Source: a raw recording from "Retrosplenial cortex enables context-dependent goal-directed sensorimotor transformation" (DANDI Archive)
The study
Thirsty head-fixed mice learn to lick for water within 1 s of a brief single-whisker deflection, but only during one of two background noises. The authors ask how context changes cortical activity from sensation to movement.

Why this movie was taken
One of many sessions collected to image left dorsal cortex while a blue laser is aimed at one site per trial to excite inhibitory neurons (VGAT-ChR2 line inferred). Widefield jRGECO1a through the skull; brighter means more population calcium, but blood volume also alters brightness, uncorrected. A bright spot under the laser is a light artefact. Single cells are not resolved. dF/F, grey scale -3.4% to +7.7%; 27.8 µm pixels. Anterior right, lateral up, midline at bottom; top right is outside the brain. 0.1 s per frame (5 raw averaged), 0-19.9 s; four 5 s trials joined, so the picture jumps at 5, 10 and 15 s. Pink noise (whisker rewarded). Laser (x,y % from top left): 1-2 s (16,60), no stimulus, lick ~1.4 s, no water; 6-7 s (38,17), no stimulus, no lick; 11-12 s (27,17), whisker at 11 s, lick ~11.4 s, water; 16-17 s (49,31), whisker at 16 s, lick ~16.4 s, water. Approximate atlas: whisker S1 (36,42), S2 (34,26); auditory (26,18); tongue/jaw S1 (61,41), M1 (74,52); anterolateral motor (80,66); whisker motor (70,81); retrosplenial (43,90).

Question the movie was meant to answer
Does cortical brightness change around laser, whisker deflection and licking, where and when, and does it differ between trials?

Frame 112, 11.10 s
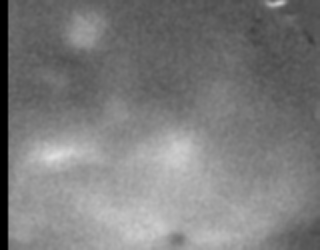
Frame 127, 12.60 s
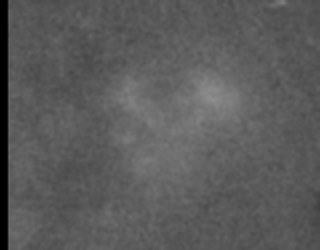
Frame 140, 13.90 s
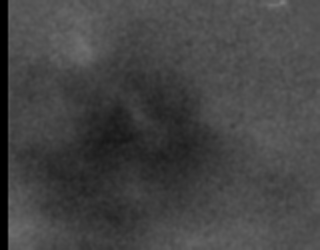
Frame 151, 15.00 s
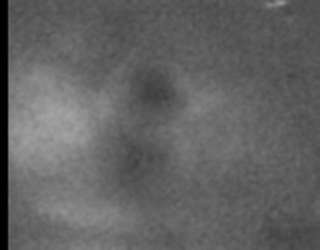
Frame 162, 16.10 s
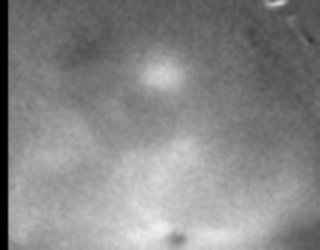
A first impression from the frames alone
Posterior cortex falls silent repeatedly at 0.3-0.4 s intervals after reward. Seen: at 13.6 s a sharply bounded posterior oval drops alone while orofacial cortex stays bright. Further dips follow at 13.9, 14.3 and 14.6 s (earlier notes), and a posterior dark patch remains at 14.7 s. No laser or stimulus is present. Known: awake mouse cortex, including visual cortex, can show slow rhythms of a few Hz in quiet states. Inference: this may be a short bout of such a rhythm starting in visual cortex and recruiting somatosensory cortex; repeated eye closure or breathing-linked modulation could also do it. Four dips cannot establish a rhythm, and 0.1 s averaging is close to the sampling limit.

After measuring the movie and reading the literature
Brief posterior cortical dimmings, not shown reward-locked
For about a second, calcium brightness over the back of one mouse's cortex dropped and recovered several times; similar abrupt drops occurred in all five calcium movies from three mice, mostly without reward, and neither a regular rhythm nor a link to reward was shown.

Two parts of the finding are not shown: that the dips are regular, and that they follow reward. At ten frames per second pure noise has a minimum every three frames, and shuffling this bout's own values gives such a train 10% of the time. A spectral test finds no significant peak, though it detects a planted 3 Hz wave. Four posterior dips at 3-4 frame spacing occur in 2 of 16 calcium trials: this one, of 4 with water, and one of 12 without. Such small numbers exclude neither a rhythm nor a weak reward effect; the 50 Hz raw frames over many trials would decide.

The dips themselves are real. About 2.2 s after a rewarded lick, posterior brightness falls in one frame while orofacial cortex stays bright. The edge is graded, 0.7-1.6 mm wide, rather than sharp. Of the next troughs, that at 13.9 s is mainly whisker and limb cortex, and that at 14.6 s spans nearly half the picture, sparing tongue/jaw S1. Strong rebounds make these swings rather than simple silence.

They are probably neural. Abrupt posterior drops number 52 in the four 0.1 s calcium movies, 10 in a laser-free one, and none in the tdTomato control; in 37 of the 52, tongue/jaw S1 changed little. This covers five movies from three mice and a single control movie. Splicing and baseline subtraction cannot make them; five-frame averaging could create the apparent regularity, and clipping flattens the deepest frame.

Several measurements go against a simple quiet-state account. Of the 52 drops, 22 fall in laser windows occupying about a fifth of the time, so the laser may promote some, although this bout began 1.6 s after the laser ended. The link between fast activity and low mean brightness differs in sign between movies. The tdTomato movie has slow troughs, one a trial, but without abrupt steps. Pooled lags peak at zero, giving no support for a start in visual cortex.

The best reading remains the known low-frequency fluctuation of waking cortex. The nearest paper opened reports widefield 3-6 Hz power in task mice, higher on disengaged trials and lower after reward. Voltage imaging shows spontaneous 5 Hz bouts in visual and retrosplenial cortex. Brain state, blinks, breathing and mechanism are untested here. The source-paper passages searched do not describe the bouts. What is left as new is only the spatial detail of one bout.

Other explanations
1) True narrow-band 3-5 Hz visual/retrosplenial oscillation, a sub-form of the best explanation, about 40%. For: zone, bout about 1 s, 72% of this bout's power at about 2.5-4.4 Hz. Against: no significant peak; intervals of 0.2-0.9 s elsewhere.

2) Reward-triggered event, about 5%. For: this bout began 2.2 s after the lick. Against: 1 of 4 watered trials, and 1 of 12 unwatered trials has the same train; published work finds reward lowers 3-6 Hz power.

3) Haemodynamic, movement or illumination artefact, about 3%. Against: 0 of 1 tdTomato movie has abrupt drops; quiet edges in this bout. Only one control movie, another mouse.

4) Blinks, eyelid or breathing, about 10%. Not testable here.

5) Laser effect or aftermath, about 7% for this bout. For: 22 of 52 drops lie in laser windows. Against: this bout starts 1.6 s after laser end; 30 of 52 fall outside and laser-free 087 has 10.

6) Drowsy local off-periods, about 15%, overlapping the best explanation. Not distinguishable without EEG or pupil.

7) Processing artefact, about 2%. Splices are at 5, 10 and 15 s, outside this bout. Five-frame averaging can blur or alias faster rhythms and imposes the apparent 0.3 s spacing limit, so it can produce the regularity but not the regional drops. The per-pixel 25th-percentile subtraction is constant in time and cannot make a dip. Black clipping flattens frame 147. Excerpting matters: this was one conspicuous bout chosen by eye.

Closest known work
Nearest: PMC7758730 (opened in passages). Same: widefield calcium imaging of task mice, 3-6 Hz fluctuations across visual, somatosensory, retrosplenial and motor cortex, stronger on disengaged trials; fluorescence follows local spiking to about 8 Hz; muscimol cuts 3-6 Hz power to 18.7%. Differs: GCaMP, power statistics rather than single dips; reward is followed by LESS 3-6 Hz power.
PMC12894671 (opened in passages). Same: spontaneous bouts (median about 0.5 s) in awake mouse visual cortex with similar oscillations in retrosplenial cortex; in evoked averages each cycle was depolarisation then hyperpolarisation. Differs: voltage imaging, 5 Hz, no task, only V1 and RSC.
PMC8018737 (not opened; abstract): familiar stimuli induce 5 Hz V1 oscillations.
PMC10015011 (not opened; abstract): local voltage waves in awake mouse cortex.
Left as new: only the single-trial spatial detail of one bout (posterior drop with orofacial sparing, then a near-hemispheric trough), which is description, not a new phenomenon.

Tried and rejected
Rhythm by permutation and spectrum, with a planted positive: not significant in this bout; 2 of 16 most active segments reached p<0.02, at 0.6 and 1.25 Hz. Posterior-leads-others lag: not seen pooled. Reward enrichment: not seen. Movement proxy: fast posterior activity against skull-edge change r=-0.33 to 0.04 in calcium movies, 0.72 in tdTomato. Low-mean link: inconsistent. "Sharply bounded": softened by edge measurement.

